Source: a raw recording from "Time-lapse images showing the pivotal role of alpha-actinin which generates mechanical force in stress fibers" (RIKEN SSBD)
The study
The authors reduce the actin crosslinker alpha-actinin in mouse C2C12 myoblasts with an shRNA against all four isoforms (a knockdown, not a knockout) and compare them with cells expressing a non-targeting shRNA. The collection holds confocal time-lapse of stress fibers, FRAP of GFP-actin, and phase-contrast migration movies.

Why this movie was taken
It is one of several recordings for a single-cell migration assay, made with knockdown and control cells on fibronectin-coated glass or soft gel. Here, live knockdown cells were seeded sparsely on a 2.3 kPa fibronectin-coated polyacrylamide gel and grown overnight. Single panel; grey is phase contrast (Nikon BioStation IM, 37 °C, 5% CO2), with no fluorescence, so alpha-actinin and stress fibers are not labelled. There are 25 frames, 10 min apart, from 0 to 240 min; 0.441 µm per pixel, field 353 x 265 µm. No stimulus or drug is recorded. Of 7 focal planes 2 µm apart, the sharpest overall is shown throughout. Contrast is fixed, so bright halos can clip; drift and background are uncorrected. A whole-field brightness change is probably instrumental, and stationary blurred rings or shading are probably out-of-focus material or optics.

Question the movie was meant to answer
How do alpha-actinin knockdown myoblasts move and change shape on a soft gel over 4 hours, if at all?

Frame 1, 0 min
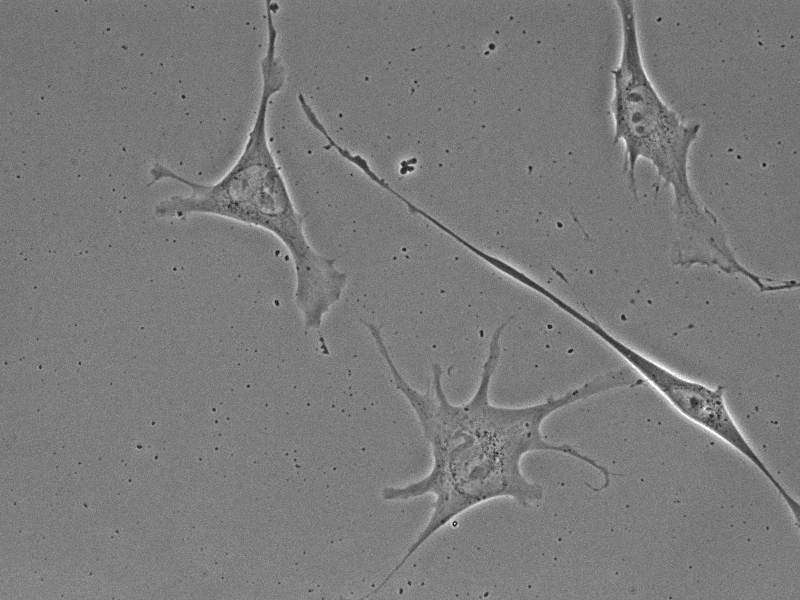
These are four mouse myoblasts, depleted of alpha-actinin and adhering through fibronectin to a gel about as soft as a compliant tissue. A myoblast normally crawls by pushing out an actin-driven lamellipodium, anchoring it through integrins and pulling on those anchors with myosin II, then releasing its rear. Alpha-actinin crosslinks actin filaments, holds stress fibers together and helps link them to adhesions, so losing it could weaken force transmission or change how protrusion and release are coordinated. The movie tests what motility remains, although without control cells here it cannot show what the knockdown itself changes.

After a night on the gel, the cells are attached and spread, with visible nuclei and granular cytoplasm, but their shapes differ. One is a spindle stretched over roughly 290 µm, its nucleus far from the end of a thin process that may be an unreleased tail. Its neighbour is star-shaped, with about eight arms in different directions and no obvious front; the smooth concave edges between arms suggest that the cortex still bears tension between anchored tips. The other two cells carry thin, fan-like lamellae at the end of a process, the likeliest sites of protrusion. One arm of the star-shaped cell reaches the spindle cell, so contact may influence both. Direction of travel cannot be read yet.

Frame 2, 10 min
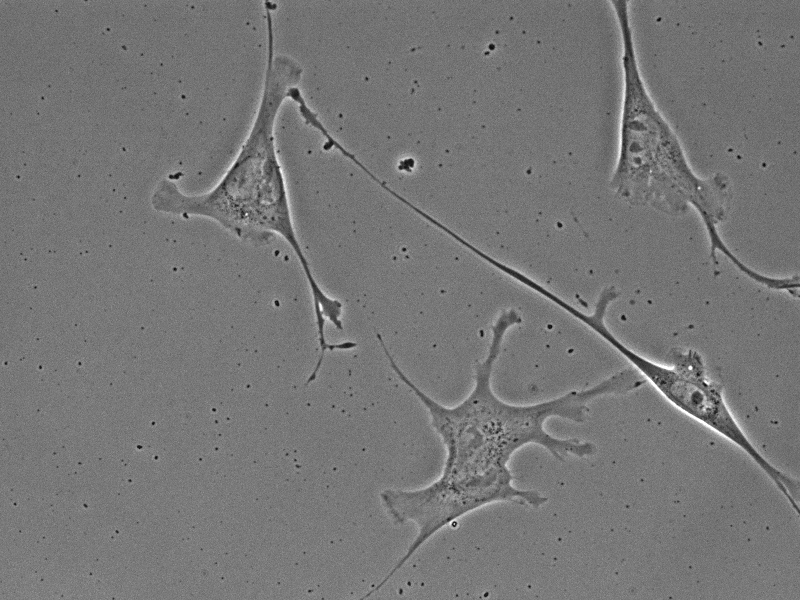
The knockdown cells are turning over protrusions quickly, so actin assembly and adhesion release both still work, but without a shared front. I called the two terminal fans the likeliest sites of protrusion; instead both collapsed within 10 minutes, leaving thin, forked or trailing processes, probably because myosin II pulled in lamellae whose adhesions had let go. The right-hand cell's nucleus moves about 13 µm toward its collapsing fan, so that end may still be pulling the body although its membrane is withdrawing; the other bodies stay almost in place.

The same two cells spread membrane elsewhere: the left-hand cell broadens its side arm and opens a lamella on its upper process, which meets the tip of the spindle cell's long extension; the right-hand cell fans out beside its nucleus. The spindle cell pushes out a side branch about 15 µm long, implying at least 1.5 µm/min, and a ruffled lobe near its nucleus, while its long process stays anchored. The star-shaped cell loses one arm and widens others. This looks like competition among protrusions, though controls would be needed to blame alpha-actinin loss.

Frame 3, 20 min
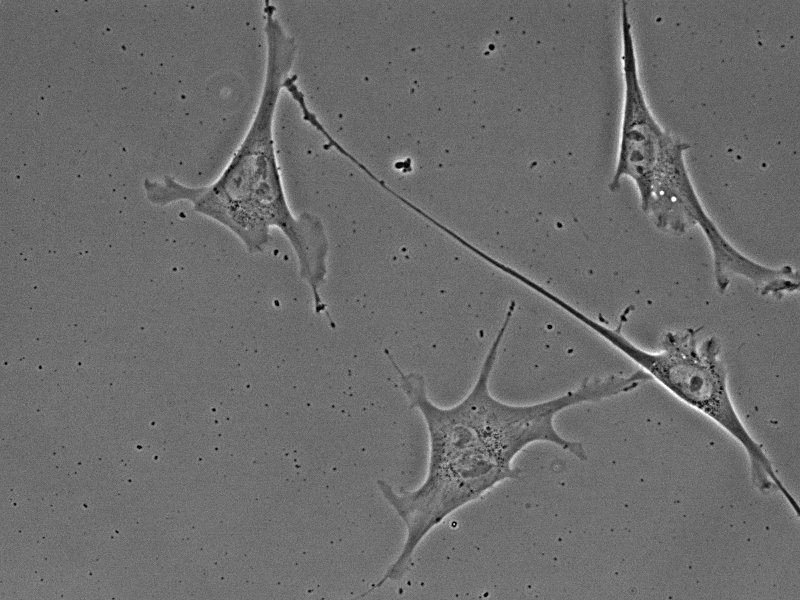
The myoblasts are still exchanging protrusions rather than committing to one, and some sites are being reused. The left-hand cell's lower forked process shortens while a broad lamella opens along its base, and the right-hand cell refills the thin lower process left by its fan's collapse. Retraction may therefore leave adhesive tracks that guide new actin growth.

The spindle cell's side branch shrinks to a beaded strand within one interval, as does the blunt tip of the star-shaped cell's upper arm. Their thin, still-extended shape suggests that cytoplasm withdrew faster than the tip adhesions released. Meanwhile the spindle cell's ruffled lobe enlarges and its nucleus shifts about 6 µm toward it, across the long axis, while the opposite edge holds. That is a possible start of repolarization, though its long process remains attached. The right-hand cell's nucleus slows to about 4 µm in this interval. Phase-bright vesicles behind its ruffling edge are probably macropinosomes.

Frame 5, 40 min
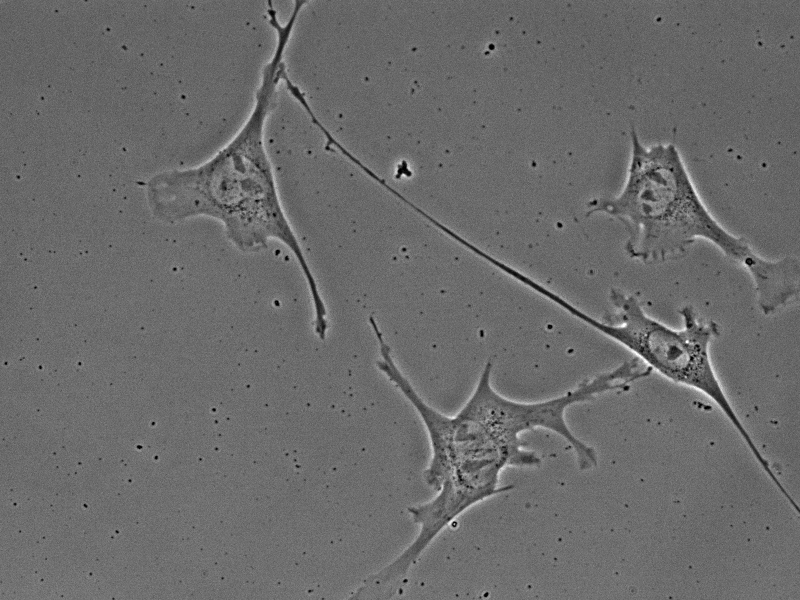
Two of the knockdown myoblasts now turn protrusion into body movement, so they can still pull themselves across the soft gel. The right-hand cell's upper process shortens by over 20 µm, then another 30 µm or so. Its nucleus moves about 8 and then 10 µm toward the fan it is widening, while a new lamella opens at the far end of its lower process. Tail release accompanies this advance, but the same nucleus moved farther in the first 10 minutes while that process was still attached, so rear adhesion is probably only one of the things limiting the cell; myosin II probably drives the retraction.

The spindle cell's nucleus travels about 17 µm, steadily, toward its long anchored process, while its opposite process thins. That corrects my reading of the long process as an unreleased tail and of movement across the axis: it now acts more like a front anchor.

The left-hand cell collapses its side arm to a thread, then refills it within 10 minutes, supporting site reuse. The star-shaped cell extends one arm and withdraws another, and both bodies barely move, probably because their pulls balance.

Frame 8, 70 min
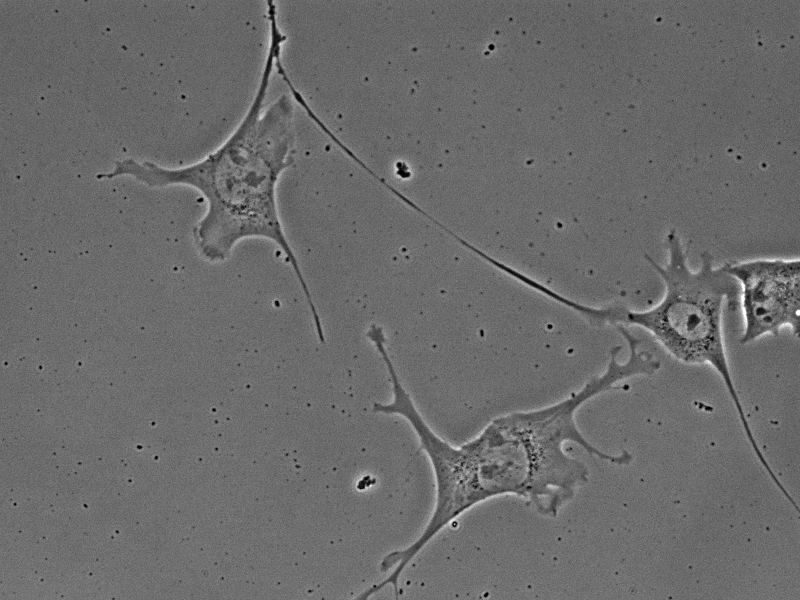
The right-hand knockdown myoblast has polarized and now crawls fast, showing that losing much of its alpha-actinin does not prevent persistent motion on soft gel. Its nucleus travels about 65 µm in 30 minutes, slower in the first 10, toward the lamella on its lower process. The fan beside its nucleus, which I took as the front, collapses to a point, and the opposite end tapers into a tail that then shortens to a blunt edge. That supports release of the rear as a limiting step, probably driven by myosin II.

Its path brings it against the spindle cell, whose lobes there persist, so contact neither halts it nor obviously suppresses protrusion. The spindle cell's nucleus shifts about 15 µm across its axis toward those lobes, so my front-anchor reading of its long process no longer holds.

The star-shaped cell absorbs its upper arm, merges short side arms into a lamella, and shifts its nucleus about 10 µm that way. The left-hand cell still trades protrusions in place.

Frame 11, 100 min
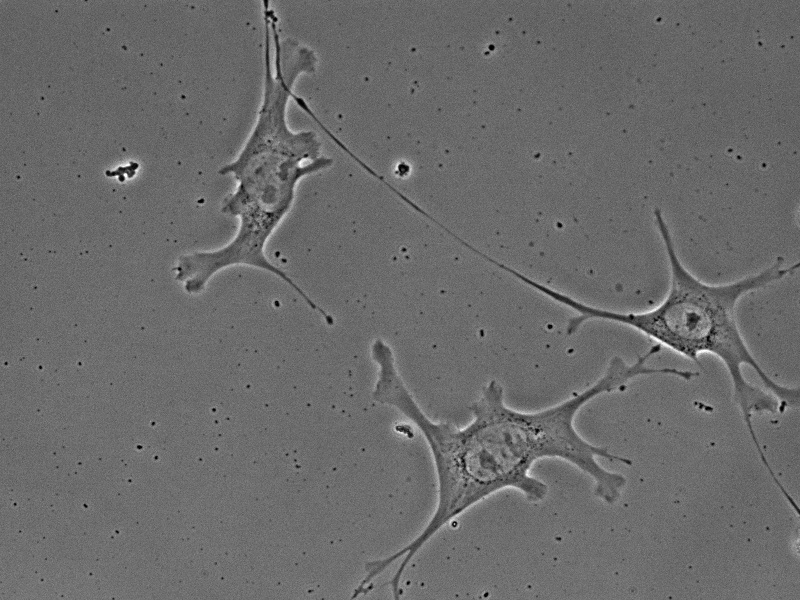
The knockdown myoblasts show that a process can apparently be lost by breaking as well as by adhesion release. The left-hand cell's side arm, which earlier collapsed and refilled, drains to a thread by 80 min. By 90 min no thread is visible, and the arm's end is left on the gel, where it contracts into a dense clump; a strand too thin for phase contrast could remain. The tip adhesions evidently outlasted the visible thread joining them to the body, probably strained by myosin II. The nucleus moves about 14 µm away by 90 min, as expected once an opposing pull is lost, then slips back about 4 µm, while lamellae spread along the upper process.

The right-hand cell leaves the field by 90 min. The spindle cell replaces its lobes with arms in several directions, yet its nucleus barely moves, consistent with balanced pulls. The star-shaped cell's lamella splits into lobes and its nucleus drifts about 5 µm sideways, so that lamella was no committed front. Without controls, breakage cannot be attributed to alpha-actinin loss.

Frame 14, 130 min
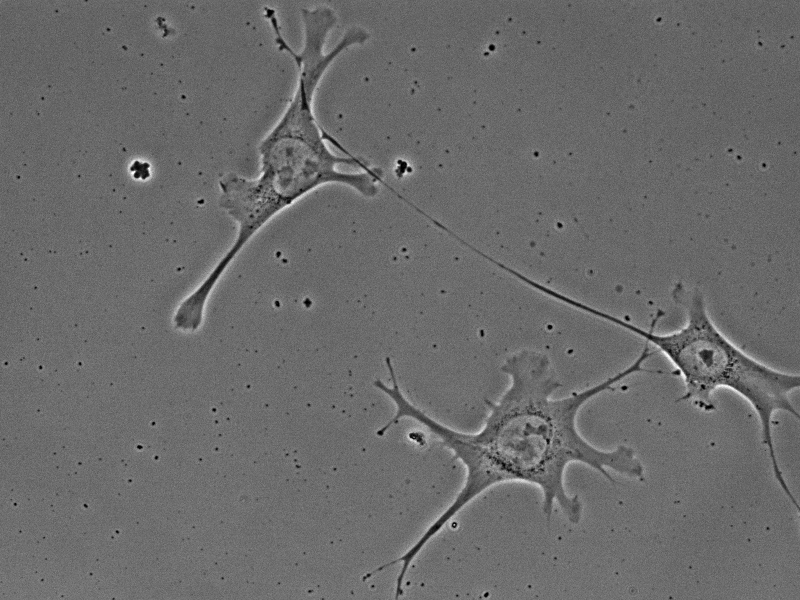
The knockdown myoblasts are shifting their bodies when the pulls on them become unbalanced, without settling on a front. The spindle cell draws in its upper arm within 10 minutes, and its nucleus then travels about 17 µm the other way, fastest between 110 and 120 min. That supports my balanced-pull reading, with myosin II probably supplying the force. A new lamella at the vacated edge by 130 min accompanies slowing.

By 110 min the left-hand cell has lost two tethers: the thin end of its upper process leaves the anchor it shared with the spindle cell's process, and its thin lower process shrinks to a spur with a clump on its former track, probably a second breakage. Its nucleus moves about 12 µm toward its spreading side arms, which overlap the spindle cell's long process. The earlier shed clump, rounded up and with no visible link to the cell, still creeps about 8 µm toward it, so an unseen tether or contractility of its own may be moving it.

The star-shaped cell builds a broad ruffling fan and moves its nucleus about 12 µm toward its right-hand arms. One arm spreads to the spindle cell and crosses its process before thinning, so contact does not immediately stop protrusion; phase contrast cannot show whether the cells adhere there.

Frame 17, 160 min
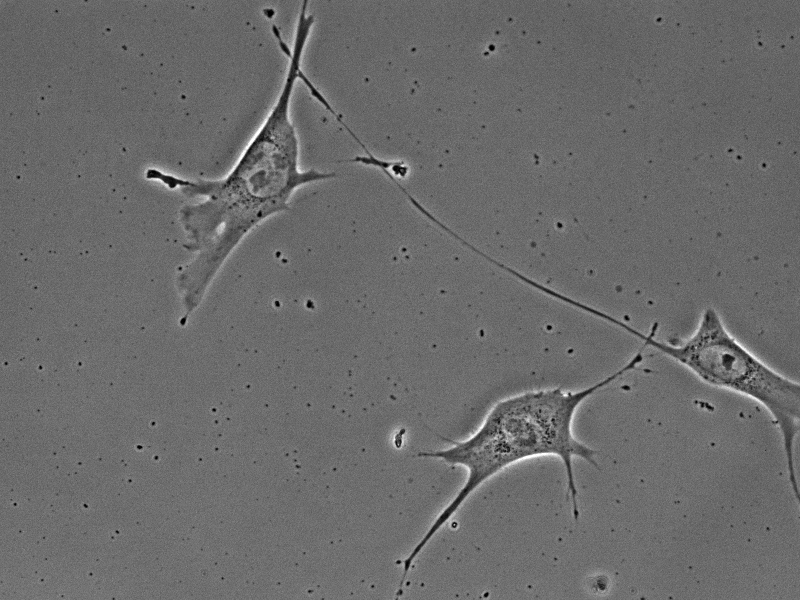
The left-hand knockdown myoblast reverses the direction in my last note, starts to polarize away from the spindle cell and reconnects with the arm fragment it had shed. Its overlapping arms shrink to a spike by 160 min, leaving material beside the spindle cell's long process, probably another shed tip. On the opposite side the old clump elongates toward the cell, a pointed arm faces it at 150 min, and by 160 min a dark strand joins them. Either the arm met and adhered to the fragment, or an unresolved strand had persisted; the first loss was therefore not final. The upper process narrows into a tail-like cable, while the lower process thins and is then refilled by a broad lamella merging from its base. The nucleus moves about 13 µm that way after 140 min, again suggesting that release of opposing anchors permits movement.

The star-shaped cell splits its fan into fingers by 140 min and absorbs them by 160 min, leaving a smooth edge between fewer arms. Its nucleus ends near its start, so the fan was no lasting front; cortical contraction probably overtook protrusion.

The spindle cell collapses its upper lamella, re-extends it nearly 30 µm in 10 minutes, then withdraws it. Its nucleus shifts about 9 µm away from the long process, which beads but holds.

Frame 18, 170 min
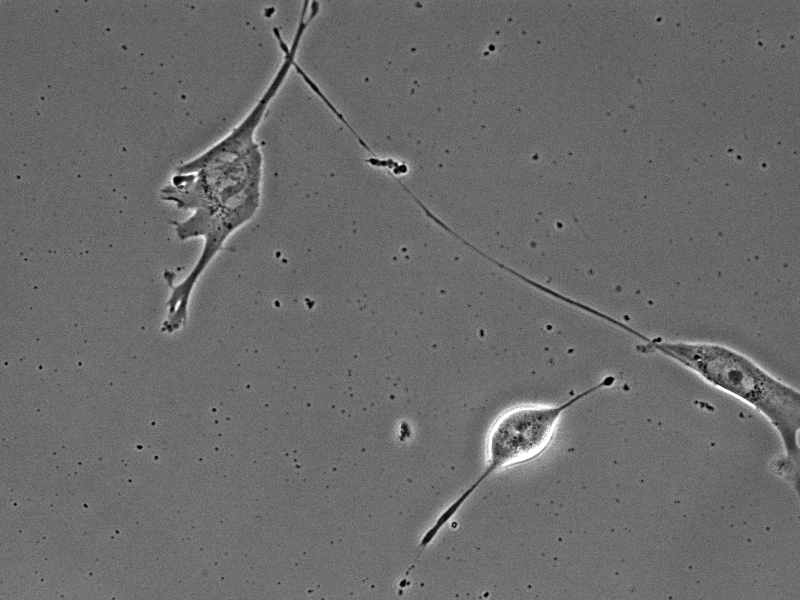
The star-shaped myoblast has released most of its adhesions and rounded up within 10 minutes. Its side arms are absorbed, leaving a compact body about 30 µm across on two opposed, tapering processes; the bright halo means it has thickened. The body barely shifts, so this is a symmetrical contraction, probably driven by cortical myosin II as adhesions let go. The arm toward the spindle cell shrinks back to a bulb, and the opposite one leaves a thread and fragments on its track. Its nuclear outline is no longer clear, so mitotic rounding is plausible, but thickness could hide a nucleus, and contractile collapse or early death would look similar. The smooth edge at 160 min may have been the start of this.

The left-hand cell loses its spike toward the spindle cell, and its nucleus moves about 18 µm the other way, extending the earlier trend, though its broad lower lamella splits into lobes over a narrow neck. The gap to its reconnected fragment closes and the dark clump now lies against the cell's edge, so the body and the fragment have been drawn together. The spindle cell absorbs its upper point and shifts about 8 µm farther from its long, still-attached process.

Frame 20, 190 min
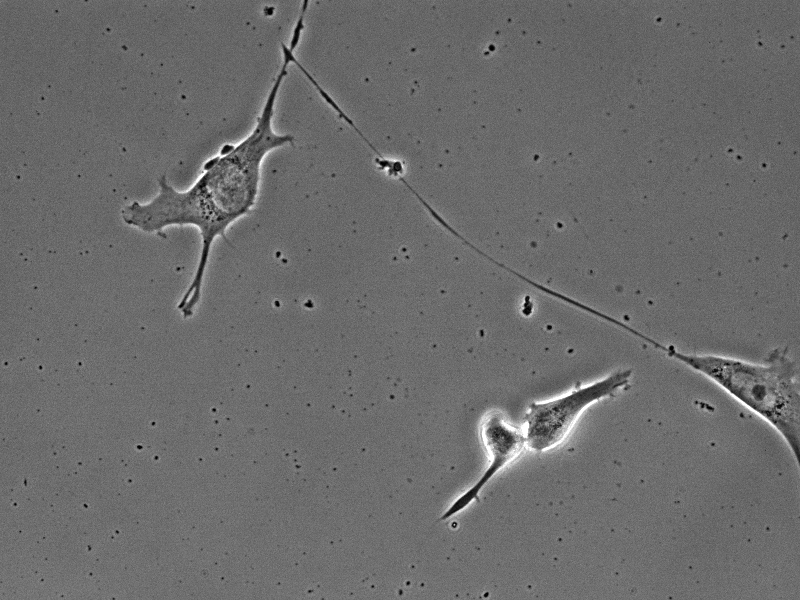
The star-shaped knockdown myoblast has divided, so its rounding was mitotic, not collapse or death. By 180 min the round body is pinched at its middle, and by 190 min two daughters, their centers moving from about 12 to over 20 µm apart, meet only at a narrow, bright neck. An actomyosin ring probably made the furrow; whether a bridge still joins them is hidden by the halo. The non-muscle alpha-actinins are found in contractile rings and described as vital for cytokinesis [PMC10046292], but this division shows only that reduced levels permit it.

The daughters separate roughly along the line of the two retained processes and respread into them: the one nearer the spindle cell builds a broad lamella, while its sister stays compact and refills the opposite process. Retained adhesions probably guided both, as in other dividing cells, where daughters respread along retraction fibers that keep a memory of the mother's shape [PMC7614879].

The spindle cell's nucleus moves about 12 µm farther from its long process, whose tip slips about 10 µm. The left-hand cell swaps its lower lamella for a sideways arm, so its polarization stalls; by 190 min its nucleus looks finely granular, without the dark nucleoli seen earlier, which could be early chromosome condensation.

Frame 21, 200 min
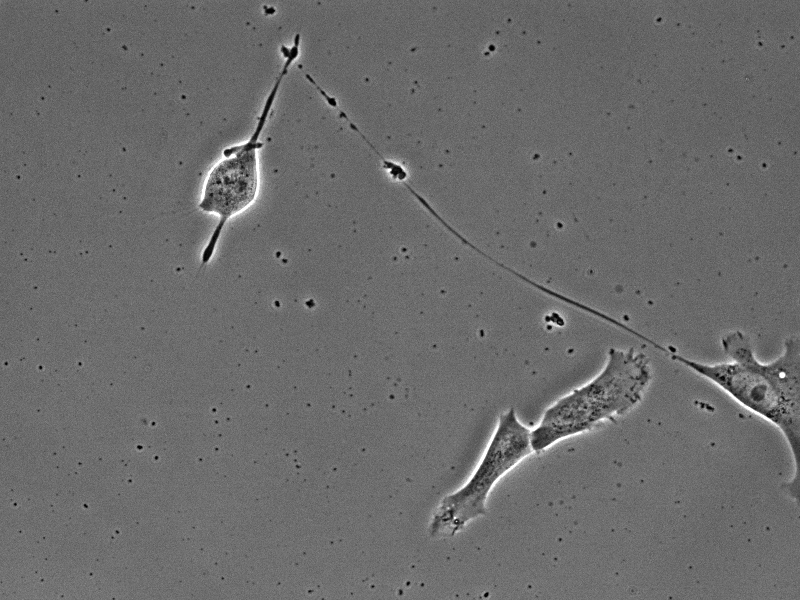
The left-hand myoblast now rounds up much as its neighbour did before dividing, so it is probably entering mitosis, though contractile collapse or early death could look alike. It absorbs its sideways arm, about 35 µm, leaving a faint retraction fiber, and draws in both ends of its long axis. The compact body barely moves and keeps two opposed processes; its nuclear outline is lost, though thickening could hide it.

The daughters respread quickly and crawl apart, their centers now about 60 µm apart, up from about 25. Each builds a ruffling lamella at its outer end, and the once compact sister has caught up, so adhesion and front assembly recover within about 20 minutes of furrowing. They still meet at a narrow junction, where an intercellular bridge may persist; phase contrast cannot resolve it.

The spindle cell's process beads and breaks at its far tip, probably under tension, yet holds nearer the body. New lobes open there, but its nucleus stays put.

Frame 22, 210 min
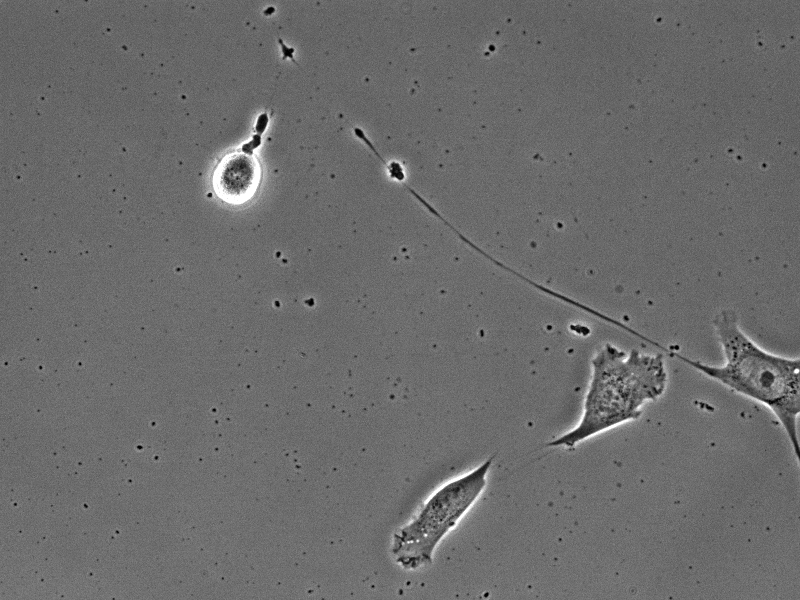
The left-hand myoblast completes its rounding, which strengthens the case for mitosis: it contracts to a strongly halo-bright, smooth body about 20-25 µm across without blebbing, although no chromosomes or furrow can be seen. It has absorbed its lower process. Its upper process recoils over 30 µm to a beaded stump, some of it probably the fragment the cell had recovered earlier. A clump stays on the gel where this process had crossed the spindle cell's, so the tip probably broke rather than released, under cortical myosin II tension.

The daughters have pulled apart, their centers moving from about 60 to over 90 µm apart. Each now leads with its outer lamella and trails a tapered tail, with a gap of roughly 25 µm and only faint retraction fibers between them. Abscission usually takes longer, so traction may have torn any bridge, as can happen in fibroblasts, though less readily on soft than on stiff gels [PMC5823655]; an unresolved thread could also remain.

The spindle cell's long process recoils over 30 µm to a bulb, stopping before the still-anchored clump. Its nucleus shifts about 8 µm as it extends its upper arm.

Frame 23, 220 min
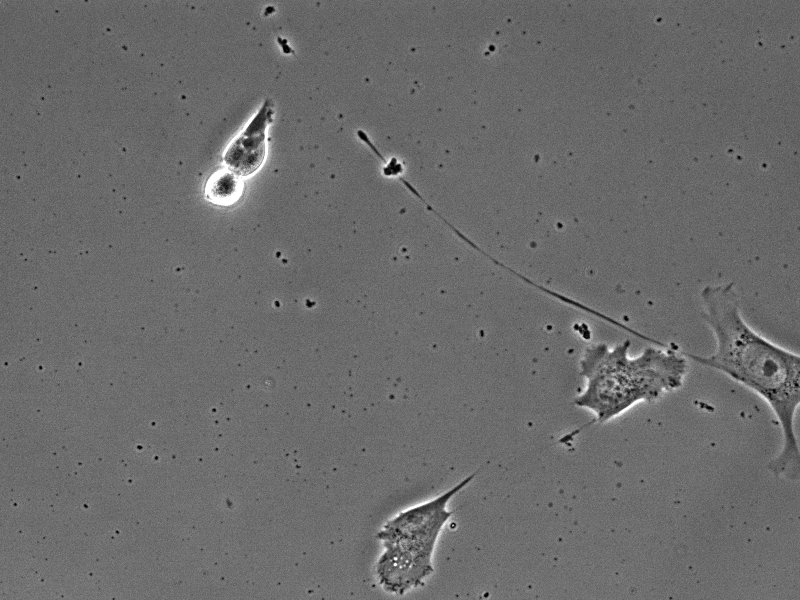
The left-hand knockdown myoblast is dividing, which settles its rounding as mitotic. A deep constriction, probably cut by an actomyosin ring, now separates two daughters whose centers lie about 17 µm apart; whether they still share cytoplasm is hidden by the halo. As in the first division, they separate roughly along the line of the retained process. The upper daughter has already lengthened into a teardrop that refills the beaded stump, while its sister, without a visible process, is still round. This supports retained adhesion guiding respreading.

The older daughters keep crawling apart, their centers now nearly 120 µm apart. One advances about 15 µm with its tail following; the other widens its lamella and reaches the spindle cell's process, while its tail drains to a thread ending in a clump.

The spindle cell extends its upper arm another 12 µm or so. Its long process keeps its far end in place but thins close to the body, so it may be about to part there.

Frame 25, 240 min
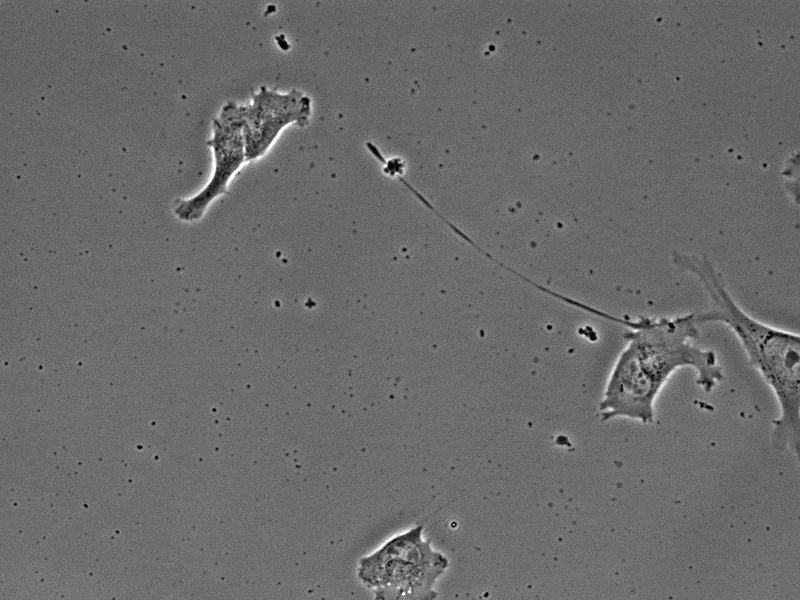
Both knockdown daughter pairs respread, but the younger pair separates more slowly. By 230 min the younger sisters have flattened side by side; by 240 min, 20 minutes after their furrow was seen, they point lamellae in roughly opposite directions, yet their centers stay only about 20 µm apart across a shared boundary. The older pair's centers were about 60 µm apart at that age, though still touching at a narrow neck. Cell adhesion or a remaining bridge could hold the younger pair. The sister without a visible process now grows one along the division axis, so a visible process was not required, although unseen retraction fibers could have guided it.

The lower older daughter draws in its tail by about 35 µm, faster in the second interval, leaving a faint fiber. The other frees its tail by 230 min and spreads along the spindle cell's process. That process thins and kinks where they meet, probably held there against the spindle cell's pull; overlap hides whether it has parted. The spindle cell extends its upper arm about 15 µm. At 240 min a ruffling edge enters the field near where the right-hand cell left; whether it is the same cell cannot be told.

Over four hours, these knockdown cells kept protruding, crawling and dividing, though most fronts were short-lived.

